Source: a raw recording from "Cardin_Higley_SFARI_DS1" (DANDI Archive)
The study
MeCP2 regulates gene expression; its loss causes Rett syndrome and its excess causes MECP2 duplication syndrome. The authors imaged large-scale neocortical activity in awake, head-fixed control, MeCP2 knock-down and MeCP2 overexpression mice.

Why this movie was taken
It is one of many recordings collected to compare these groups, and was not chosen for what it shows. Mouse 106 is a female from the CRISPR control group. The dorsal neocortex, both hemispheres, is seen from above. GCaMP (470 nm excitation) brightens with neural activity pooled over many cells per pixel; the authors corrected for blood flow. Left: fluorescence, fixed contrast. Right: dF/F against each pixel's mean over this clip, from -2.2% (black) to +6.5% (white), smoothed, with dim or noisy pixels damped. Midline and rear-vein changes are likely residual blood signal; mottling is noise. The clip is 59.7 s of a longer session: 200 frames, about 0.3 s apart, each averaging 3 raw frames taken at 10 Hz. Lines were subsampled and interpolated; motion and bleaching were not corrected for this movie. Scale and orientation are not recorded. No stimulus is listed. Wheel speed, in 2 s means, is 0 except at about 40-46 s (2, 7, 6 cm/s); face movement varies between 8 and 30 on a 0-100 session scale.

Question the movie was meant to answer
How does activity vary over time and across the dorsal cortex in a control mouse, and does it relate to running or face movement?

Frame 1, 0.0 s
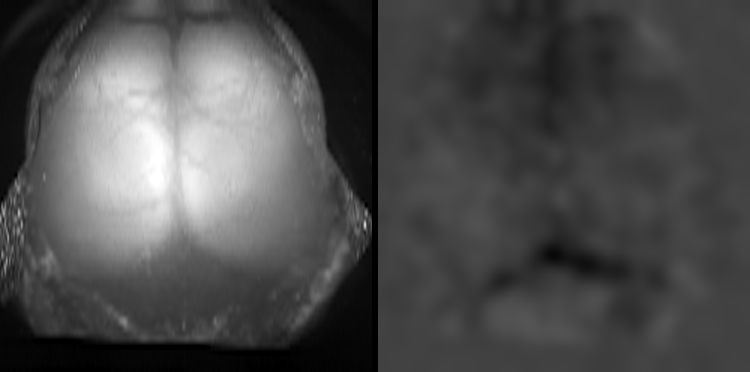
The dorsal neocortex of an awake, stationary mouse is close to its average activity for this minute, with no area clearly active. Both hemispheres lie on either side of the midline sinus. The narrowing end with the transverse vessel is probably frontal, near the olfactory bulbs, with motor cortex behind it, then somatosensory, retrosplenial (along the midline) and visual cortex toward the rear veins.

When neurons fire, calcium enters through voltage-gated channels and GCaMP brightens, so each pixel pools spiking and neuropil input from many cells. Raw brightness mostly reflects expression, illumination and overlying tissue, so the bright medial cortex need not be more active. In other work, thalamic input, long-range and callosal connections coordinate activity across areas, while arousal-linked cholinergic and noradrenergic input shifts it during running and facial movement (PMC10238096). The recording asks how such activity varies in a control mouse with presumably normal MeCP2, as a reference for altered dosage.

Here dF/F is nearly uniform over most of the cortex and about 0.5% below the mean frontally, which may be a small momentary dip in frontal drive or noise. The strongest dip follows the rear veins and is probably residual blood signal rather than neuronal silence. One frame cannot show whether activity is rising or falling.

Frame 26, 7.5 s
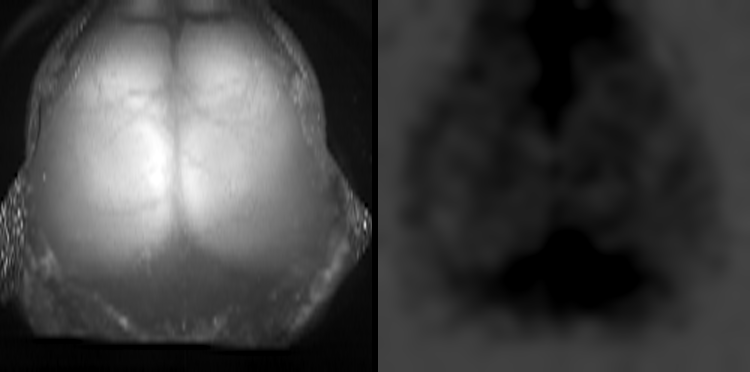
Cortical activity fluctuates weakly while the mouse stands still, with two shared falls across both hemispheres. Around 2.4-3.6 s, paired frontal and probable motor areas rise slightly above their mean, joined by more lateral, probably somatosensory patches, while the medial posterior cortex dips. All areas then sink together, to about 1-1.7% below their mean at 4.2-4.8 s, frontal cortex lowest. A weak rise follows at 5.4-6.3 s, again mainly frontal and lateral. The matching sides suggest shared drive, probably through callosal and thalamic connections, and no running is needed to produce it.

By 7.5 s almost the whole dorsal cortex is again about 1-1.5% below its mean, a drop over about a second. Falling arousal fits, since mean face movement drops from 21 in the first 2 s to 8-12 from 2 to 8 s. However, the deepest losses lie along the frontal midline and rear veins, so blood volume absorbing light beyond what the correction removed probably contributes. Face movement averaged over 2 s cannot be matched to single swings.

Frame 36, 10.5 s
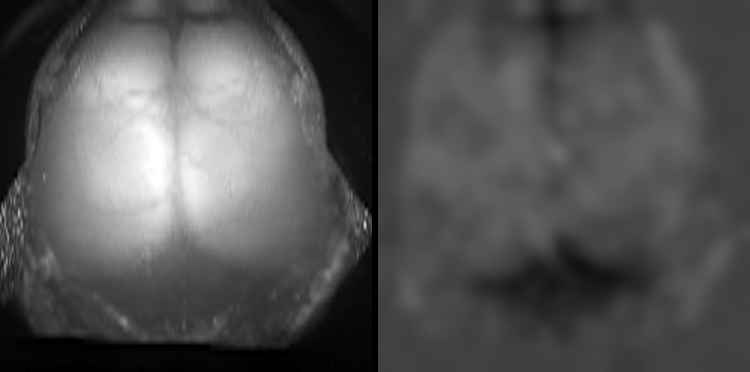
The cortex stays mostly in a low state for nearly 3 s, then rises across both hemispheres together. From 7.5 to 10.2 s nearly all areas remain below their mean, except for one frame at 8.7 s, when somatosensory, retrosplenial and visual areas briefly return to it. A lift at 8.1 s in lateral, probably somatosensory cortex is stronger in one hemisphere and fades by 8.4 s, so it may be a local burst of input or noise.

Between 10.2 and 10.5 s, frontal, somatosensory and medial areas step from about 0.5-1% below to roughly 1% above their mean within one frame, with no resolved starting area. So fast and broad a reversal fits a volley of shared thalamocortical or arousal-linked drive and is faster than most blood-volume changes, but an error in the blood-flow correction could also move all areas together. The surface vessels stay in register, so sideways brain movement is unlikely. The wheel is still and mean face movement stays low (10-13), so neither explains the rise. The rear veins stay low while cortex recovers, supporting a separate vascular contribution there.

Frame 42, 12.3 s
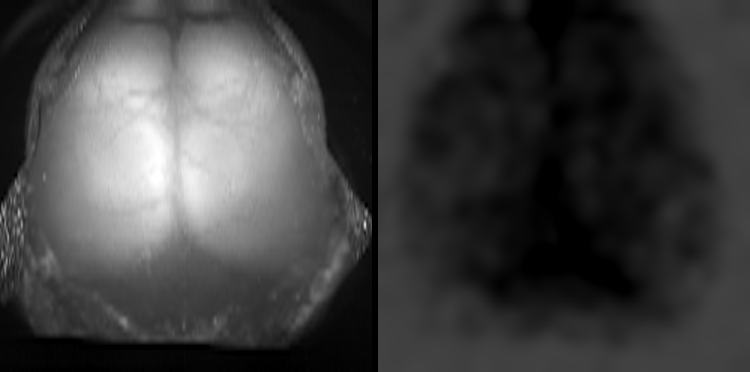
The cortex does not hold the high state of 10.5 s. By 10.8 s most of both hemispheres are below their mean, with posterior areas lower than frontal ones. They recover partly toward the mean by 11.4 s, then sink to about 1-1.7% below it at 12.3 s, the lowest broad state so far.

The second decline takes nearly a second and involves both sides, so it could reflect reduced shared thalamocortical or arousal-linked drive, and mean face movement is still low at about 13. The midline and rear veins are low as well, so blood signal left over from the correction may deepen it. The two cannot be separated here.

The 10.5 s peak vanished within one frame. That is fast for calcium to clear from GCaMP, so it was either a very short volley read by a fast indicator or an error in the blood-flow correction. Running cannot explain the swings, since the wheel is still.

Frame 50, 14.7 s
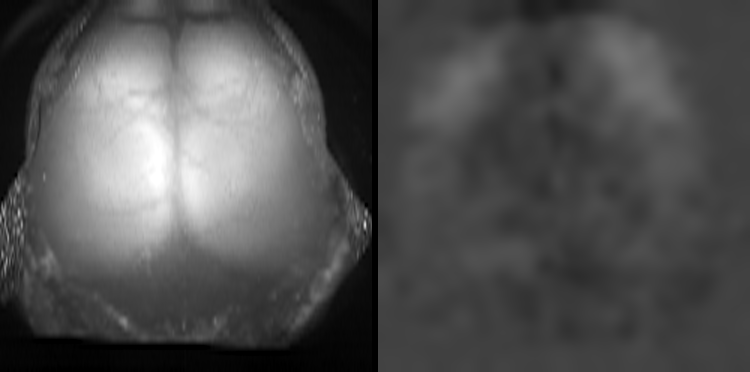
Anterolateral cortex becomes active on both sides while the rest of the dorsal cortex stays near or below its mean. These areas are raised by about 0.5-1% at 12.6-12.9 s and fall back to their mean at 13.2 s. At 13.8 s they are still near their mean while medial and posterior cortex drops about 1% below its own. They then emerge by 14.4 s and strengthen to roughly 1-1.5% above their mean at 14.7 s. The position suggests lateral frontal motor cortex and perhaps neighbouring orofacial somatosensory cortex, areas that engage during whisking, licking and facial movement in other work. A brief orofacial movement is possible, but mean face movement is low here (13-15), so the movie gives no positive sign of one; the wheel is still.

The matched sides fit callosal or shared thalamic drive. Growth over successive frames, in a pattern unlike the global swings, makes a neuronal source more convincing than at 10.5 s.

The 12.3 s low mostly reversed within one frame, midline included, too fast for slow blood volume to be its main cause. The rear-vein dip persists longer, fading only by 14.7 s, as residual blood signal might.

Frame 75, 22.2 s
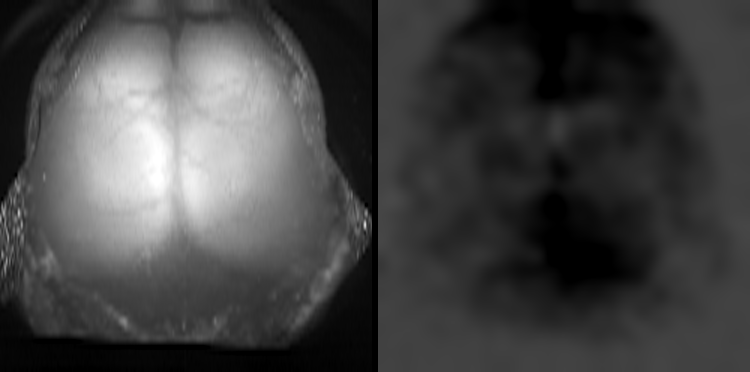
The anterolateral areas engage a second time, more strongly than before, then frontal cortex drops into repeated low states while the mouse stands still. Their first activation is gone by 15.0 s. At 15.3 s somatosensory and medial cortex instead rise about 1% for one frame, without the anterolateral pair. The pair returns at 16.5 s, peaks at about 2% above its mean on both sides at 16.8 s, when the rest of the cortex is only slightly raised, and fades by 17.4 s. This recurrence supports a real bilateral motor or orofacial network. Mean face movement is only 12-15 here, so a large facial movement is not its obvious cause; a short one could be lost in 2 s means.

Frontal cortex falls by 17.7 s while posterior cortex stays near its mean; by 18.6 s most of the cortex is low. It nears its mean by 19.8 s. At 21.0-21.3 s frontal cortex is low again while medial posterior cortex is slightly raised, so the two regions do not simply share one global signal. By 22.2 s both are low, probably through reduced shared drive. However, the deepest losses, near -2% or below, follow the frontal midline and the rear veins, mainly on one side, so residual blood signal probably exaggerates the decline.

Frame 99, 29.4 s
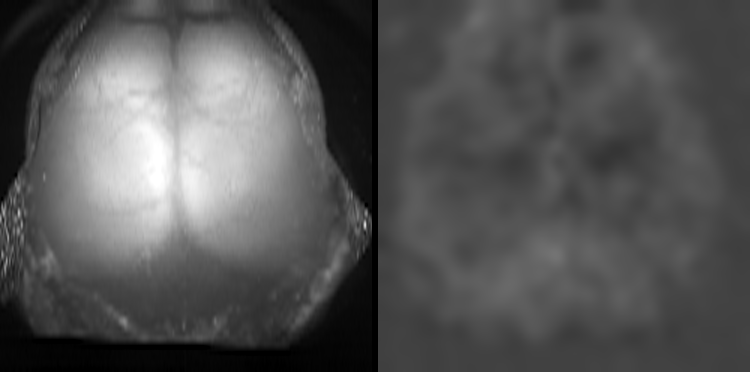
The cortex returns from the 22.2 s low to near its mean, but without any distinct active area. Most areas recover by 22.5-23.4 s, dip to about 1% below their mean at 24.0 s, stay slightly low, and are lowest frontally at 25.8 s. At 27.0 s posterior cortex is slightly raised while frontal cortex stays slightly below its mean. By 29.4 s most areas are only about 0.5% above theirs. The anterolateral motor or orofacial pair does not stand out, so that network is probably not strongly engaged. Weak shared thalamocortical or arousal-linked drive could cause these small shifts, but noise could too; the wheel is still. Mean face movement rises to 26 at 24-26 s while cortex is low, so more facial movement does not immediately raise activity here.

The midline and rear veins swing more than cortex, and partly independently: the rear dip remains deep at 23.4 s after cortex recovers, shallows by 24.6 s, then returns by 25.5 s and again at 27.9 s. Residual blood signal or vessel pulsation probably contributes there.

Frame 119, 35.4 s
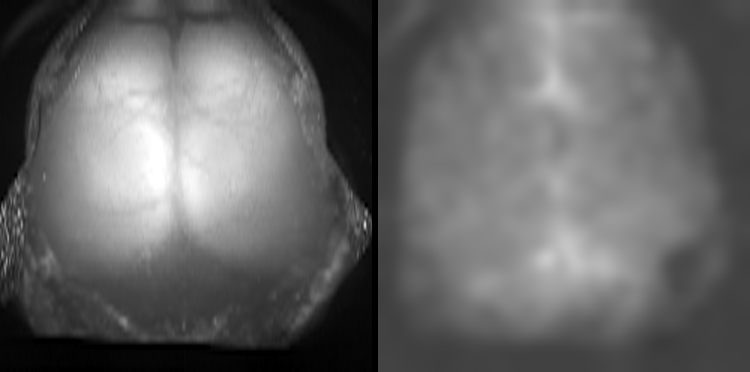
The cortex ends this interval in the broadest high state so far, reached in two steps. At 34.5 s most areas are near or slightly below their mean. At 34.8 s retrosplenial and visual cortex jumps to about 1.5-2% above it and frontal cortex to only about 0.5%. All fall back toward 0.5-1% at 35.1 s, then both hemispheres reach about 2-2.8% at 35.4 s, lateral and anterolateral areas somewhat less. The first step is therefore posterior, whereas the second recruits nearly all areas within one frame. A shared thalamocortical or arousal-linked volley could do this. The wheel is still, so running is not the cause, but mean face movement is at its highest of the minute (29-30 over 32-36 s), so arousal or facial movement is a plausible partner. The midline and rear veins rise most, so residual blood signal contributes, and one frame cannot show whether the state lasts.

Before this, frontal cortex is low from 30.3 s and lowest at 31.2-31.8 s (about -1.5% near the midline), while posterior cortex rises to about 1% above its mean; both are back close to their mean by 32.4 s. The frontal dip is deepest on the midline sinus, so a vascular part is likely.

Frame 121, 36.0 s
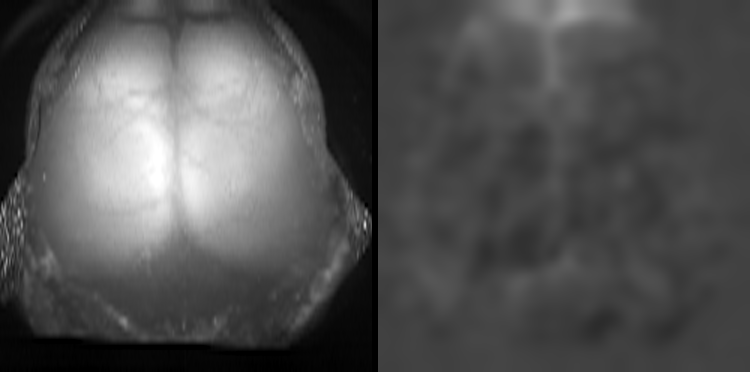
The high level at 35.4 s was a brief transient rather than a sustained state. Both hemispheres fall together, from about 2-2.8% above their mean to roughly 1-1.5% by 35.7 s, then to their mean or slightly below by 36.0 s. Medial posterior, probably retrosplenial and medial visual, cortex ends lowest, at about -0.5% in places, more clearly in one hemisphere.

A brief shared thalamocortical or arousal-linked volley could end this way, as firing stops and calcium is cleared. A fall over about 0.6 s suits a fast GCaMP but would be quick for a slow variant, so an error in the blood-flow correction remains possible; the surface vessels stay in register, which makes sideways brain motion unlikely. The wheel is still, so neither the rise nor the fall needs running.

The midline and rear veins remain raised at 35.7 s while cortex falls, and by 36.0 s the front edge, near the transverse vessel and probable olfactory bulbs, is the highest region. Such separate timing suggests residual blood signal there, rather than frontal cortical activation.

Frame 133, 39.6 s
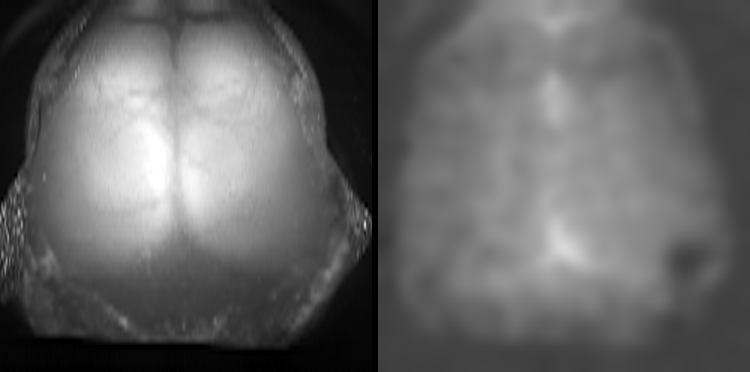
The cortex leaves a quiet state and enters a broad rise about as large as that at 35.4 s, just as the wheel record approaches its running period. Both hemispheres hover near their mean from 36.6 s, with a brief medial rise of about 1-1.5% at 37.5 s, and sink to about 0.5% below it at 38.1-38.4 s. By 39.0 s most areas are back near their mean, and by 39.6 s somatosensory, retrosplenial and visual areas are about 2.5-3% above it, with frontal and lateral cortex somewhat lower.

In other work, cholinergic and noradrenergic input rises with whisker movement and locomotion across dorsal cortex (PMC10238096), so preparation or onset of movement is a plausible cause here. The 2 s wheel means cannot establish which came first.

The rear midline, where the veins meet, brightens by 38.4 s while cortex is low, then reaches about 5%, so residual blood signal probably contributes there. The surface vessels stay in register, so sideways brain motion is not a likely source of the rise.

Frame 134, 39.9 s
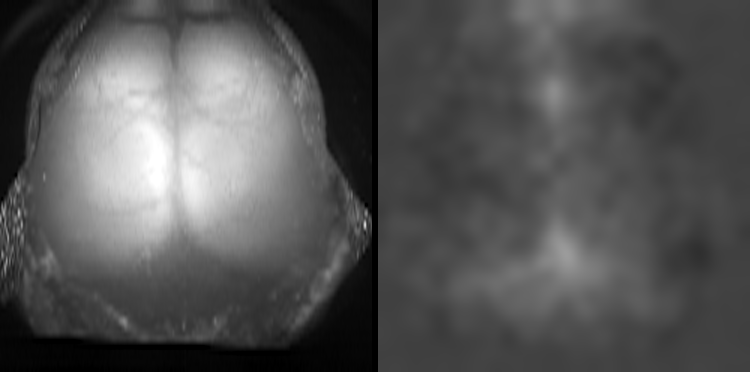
The broad rise at 39.6 s collapses within one frame: somatosensory, retrosplenial and visual areas fall from about 2.5-3% above their mean to roughly 0.5-1%, and lateral frontal cortex on one side returns to its mean or just below. A brief volley of shared thalamocortical or arousal-linked drive would leave calcium to be pumped out and unbind from GCaMP. Losing about four-fifths of the signal in some 0.3 s is fast for that, especially across all areas at once.

The rise is therefore weak evidence for running onset. A short neural burst read by a fast indicator and an error in the blood-flow correction both remain possible. Sideways brain movement does not explain it, since the surface vessels stay in register and a shift cannot raise all areas together. Running-related arousal would be expected to hold cortical activity up for longer, and this has not yet appeared.

The frontal midline and rear veins stay about 2% up and tissue ahead of the transverse vessel about 1% up while cortex falls, consistent with lingering residual blood signal there.

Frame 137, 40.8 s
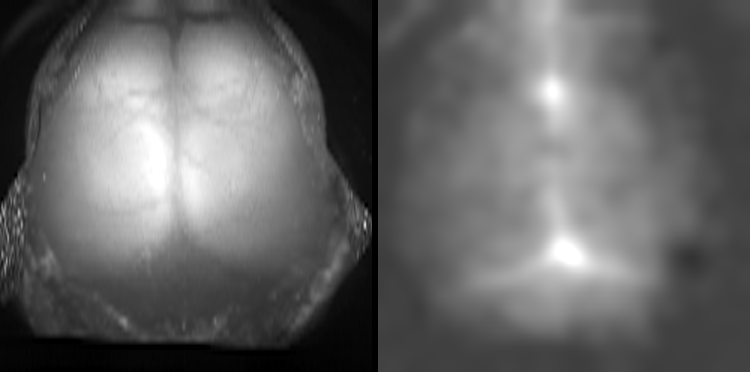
The cortex enters another broad high state as the wheel record reaches its running period. At 40.2 s most areas are near their mean, the lateral ones about 0.4% below it, and by 40.5 s medial and posterior areas are already about 0.5-1% up. They then jump within one frame to roughly 2-3% at 40.8 s, with medial somatosensory, retrosplenial and visual areas above lateral frontal and lateral somatosensory cortex (about 1-1.5%). Running-linked cholinergic, noradrenergic and thalamic drive could recruit them together, but the 2 s wheel means cannot place the first step relative to this rise. Mean face movement is similar just before and at this point (23, then 25).

The frontal midline and rear venous confluence rise more steeply than cortex at 40.5 s and reach the display ceiling at 40.8 s. Altered venous blood volume during locomotion probably contributes heavily there. The surface vessels stay in register, so sideways displacement of the brain is unlikely to. Whether the high state persists will matter, since the 39.6 s rise did not.

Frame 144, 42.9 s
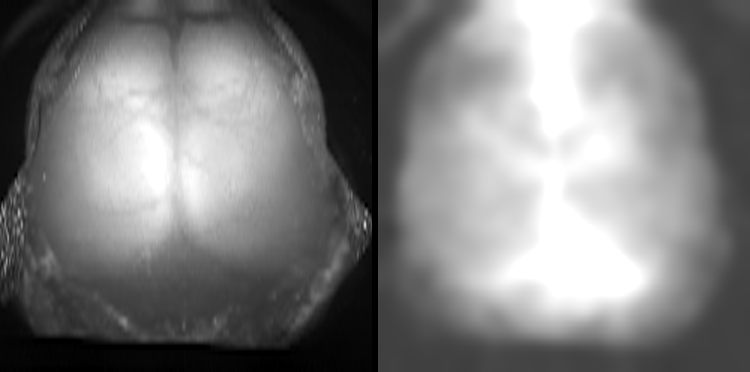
The cortex now holds an elevated state during the running period, unlike the brief rise at 39.6 s. From 41.1 to 42.6 s most of both hemispheres stay roughly 1-3% above their mean, and paired patches beside the midline, behind frontal cortex, stand out throughout, at about 3-3.7%. Their position suggests hindlimb or trunk somatosensory and neighbouring motor cortex, which stepping would engage through sensory feedback and motor drive. Persistence and matched sides make running-linked neural activity more convincing than at 40.8 s.

At 42.9 s most areas leap within one frame to about 4-6%, lateral and lateral frontal cortex least (about 3-3.5%). Running-linked arousal could recruit neurons this broadly. But the midline and rear veins rise about twice as much as most cortex, saturating the display and widening greatly, so residual blood signal or an error in its correction probably inflates the jump. The surface vessels stay in register and the surrounding implant does not brighten, so sideways motion or a change in illumination is unlikely.

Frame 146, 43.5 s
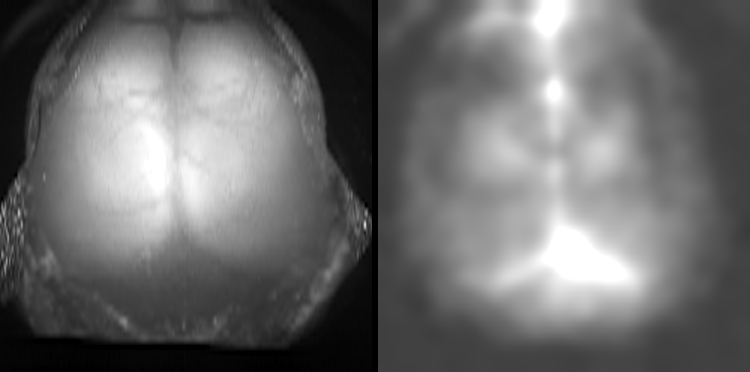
The cortex loses its broad surge but keeps its running-period elevation, and paired medial areas then become the clearest active sites. Within one frame of 42.9 s, most of both hemispheres fall from about 4-6% to roughly 1.5-4% above their mean, lateral and lateral frontal cortex lowest. So large a loss in 0.3 s is fast for GCaMP, and the midline narrows with it, so residual blood signal or correction error probably made part of the surge.

By 43.5 s the two patches beside the midline, probably hindlimb or trunk somatosensory and adjoining motor cortex, hold at about 4%, with peaks near 5%, while motor cortex in front of them and lateral cortex sink slightly further. This local, bilateral persistence supports genuine neural activity, probably sensory feedback and motor drive from stepping added to running-linked arousal. Slight sideways motion is unlikely to make it, as the surface vessels stay in register; individual steps are not resolved.

The frontal midline and rear veins stay near the display ceiling after cortex falls, suggesting a separate vascular signal.

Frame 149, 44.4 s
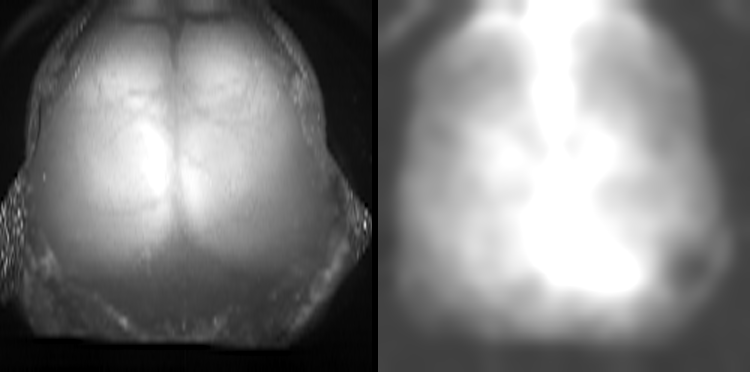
The paired medial areas, probably hindlimb or trunk somatosensory and adjoining motor cortex, reach their strongest local activity so far as running continues. At 43.8 s both reach the display ceiling, at least 6.5% above their mean, while the whole cortex also rises, to about 2.5% laterally and 4-5% in retrosplenial and visual cortex. The patches exceed the cortex around them by more than in any earlier frame, and the rear venous signal shrinks at the same time, so they do not simply follow it. Matched bilateral focus supports stepping-related sensory feedback and motor drive, probably added to running-linked arousal. By 44.1 s the patches drop to about 4%, yet remain distinct; cortex falls with them, so part of the peak was the shared swing.

At 44.4 s nearly all cortex jumps to about 3-6%, lateral areas least, and saturation spreads from the midline and rear veins, masking the medial patches' inner edges. This resembles the 42.9 s surge, which collapsed within a frame. The veins again rise about twice as much as most cortex, so residual blood signal or correction error probably contributes heavily, although a shared arousal-linked volley remains possible. The surface vessels stay in register, which argues against sideways brain displacement.

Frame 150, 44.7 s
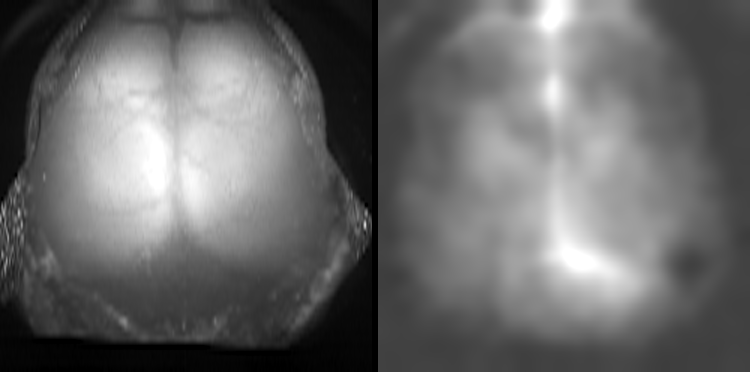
The cortex again drops from a global surge to a lower running-period level, while the paired medial areas stay active. Within one frame, most of both hemispheres fall from about 5-6% to roughly 2.5-3.5% above their mean, and lateral and lateral frontal cortex to about 1.5%. This repeats the rapid collapses after 39.6 and 42.9 s. Even if a shared arousal-linked volley contributed, so large a loss in 0.3 s, with the veins changing most, makes residual blood signal or correction error a likely source of part of the surge.

The two probable hindlimb or trunk somatosensory and motor areas remain distinct from motor and lateral cortex at about 3.5-4%. Lower-signal tissue now separates them from the midline, and the midline between them is no brighter than they are, so they are unlikely to be spillover from the sinus. That supports continuing stepping-related sensory feedback and motor drive. The surface vessels stay in register, so sideways motion across uneven tissue is an unlikely source. The frontal midline and rear veins stay highest, again decoupled from cortex.

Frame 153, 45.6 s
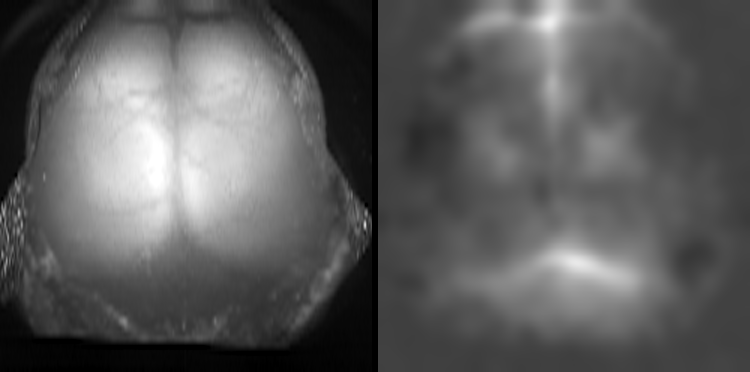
The cortex winds down toward its resting level near the end of the running period, while the paired medial areas fade more slowly than the tissue around them. Most of both hemispheres fall from about 2.5-3.5% above their mean to roughly 1.5-2.5% by 45.0 s, then drift to about 1% by 45.6 s. Lateral cortex in one hemisphere slips slightly below its mean.

The two probable hindlimb or trunk somatosensory and motor areas persist at about 1.5-2%. The midline between them falls to or below their level, with a dark spot there at 45.3 s. This further separates them from the sinus signal and supports local neuronal activity, probably continuing stepping-related feedback or calcium still clearing after it.

The graded decline after 45.0 s fits waning running-linked arousal better than the earlier one-frame collapses do. But the wheel means cannot show whether the mouse has already slowed; mean face movement stays at 28. The rear veins and the front edge stay raised, probably as residual blood signal.

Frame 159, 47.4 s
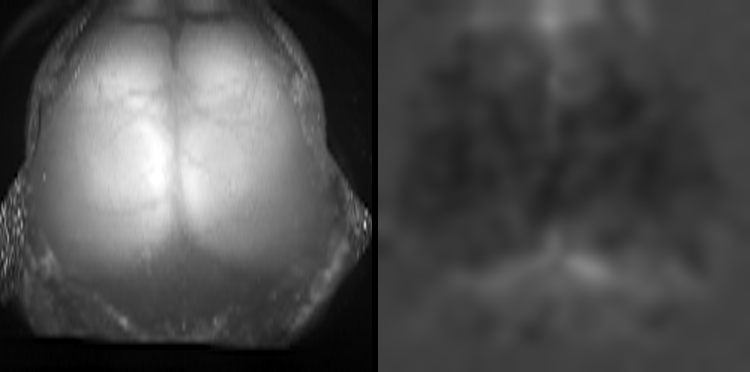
The paired medial areas, probably hindlimb or trunk somatosensory and adjoining motor cortex, disengage as the running period ends. They fade from about 1.5-2% above their mean at 45.6 s to roughly 1% at 46.2 s, one side staying slightly higher, are barely distinct at 46.5 s and cannot be picked out by 46.8 s. A graded loss over about a second fits stepping-related feedback and motor drive stopping while calcium clears, and supports the link to running, although wheel timing is too coarse to prove it. Mean face movement is still 28 over 46-48 s, as high as during running, so facial movement alone does not hold these areas or the wider cortex up.

Both hemispheres then rise together to about 1-1.5% at 47.1 s, without the medial pair, and drop to roughly 0.5% below their mean by 47.4 s. A fall that fast and uniform may include an error in the blood-flow correction, though waning arousal-linked drive may contribute. The running period also raises the clip mean, so this low need not mean suppression below rest.

The front edge peaks around 45.9 s, and the rear veins, though falling, are still about 1.5% up at 47.4 s, outlasting cortex as residual blood signal might.

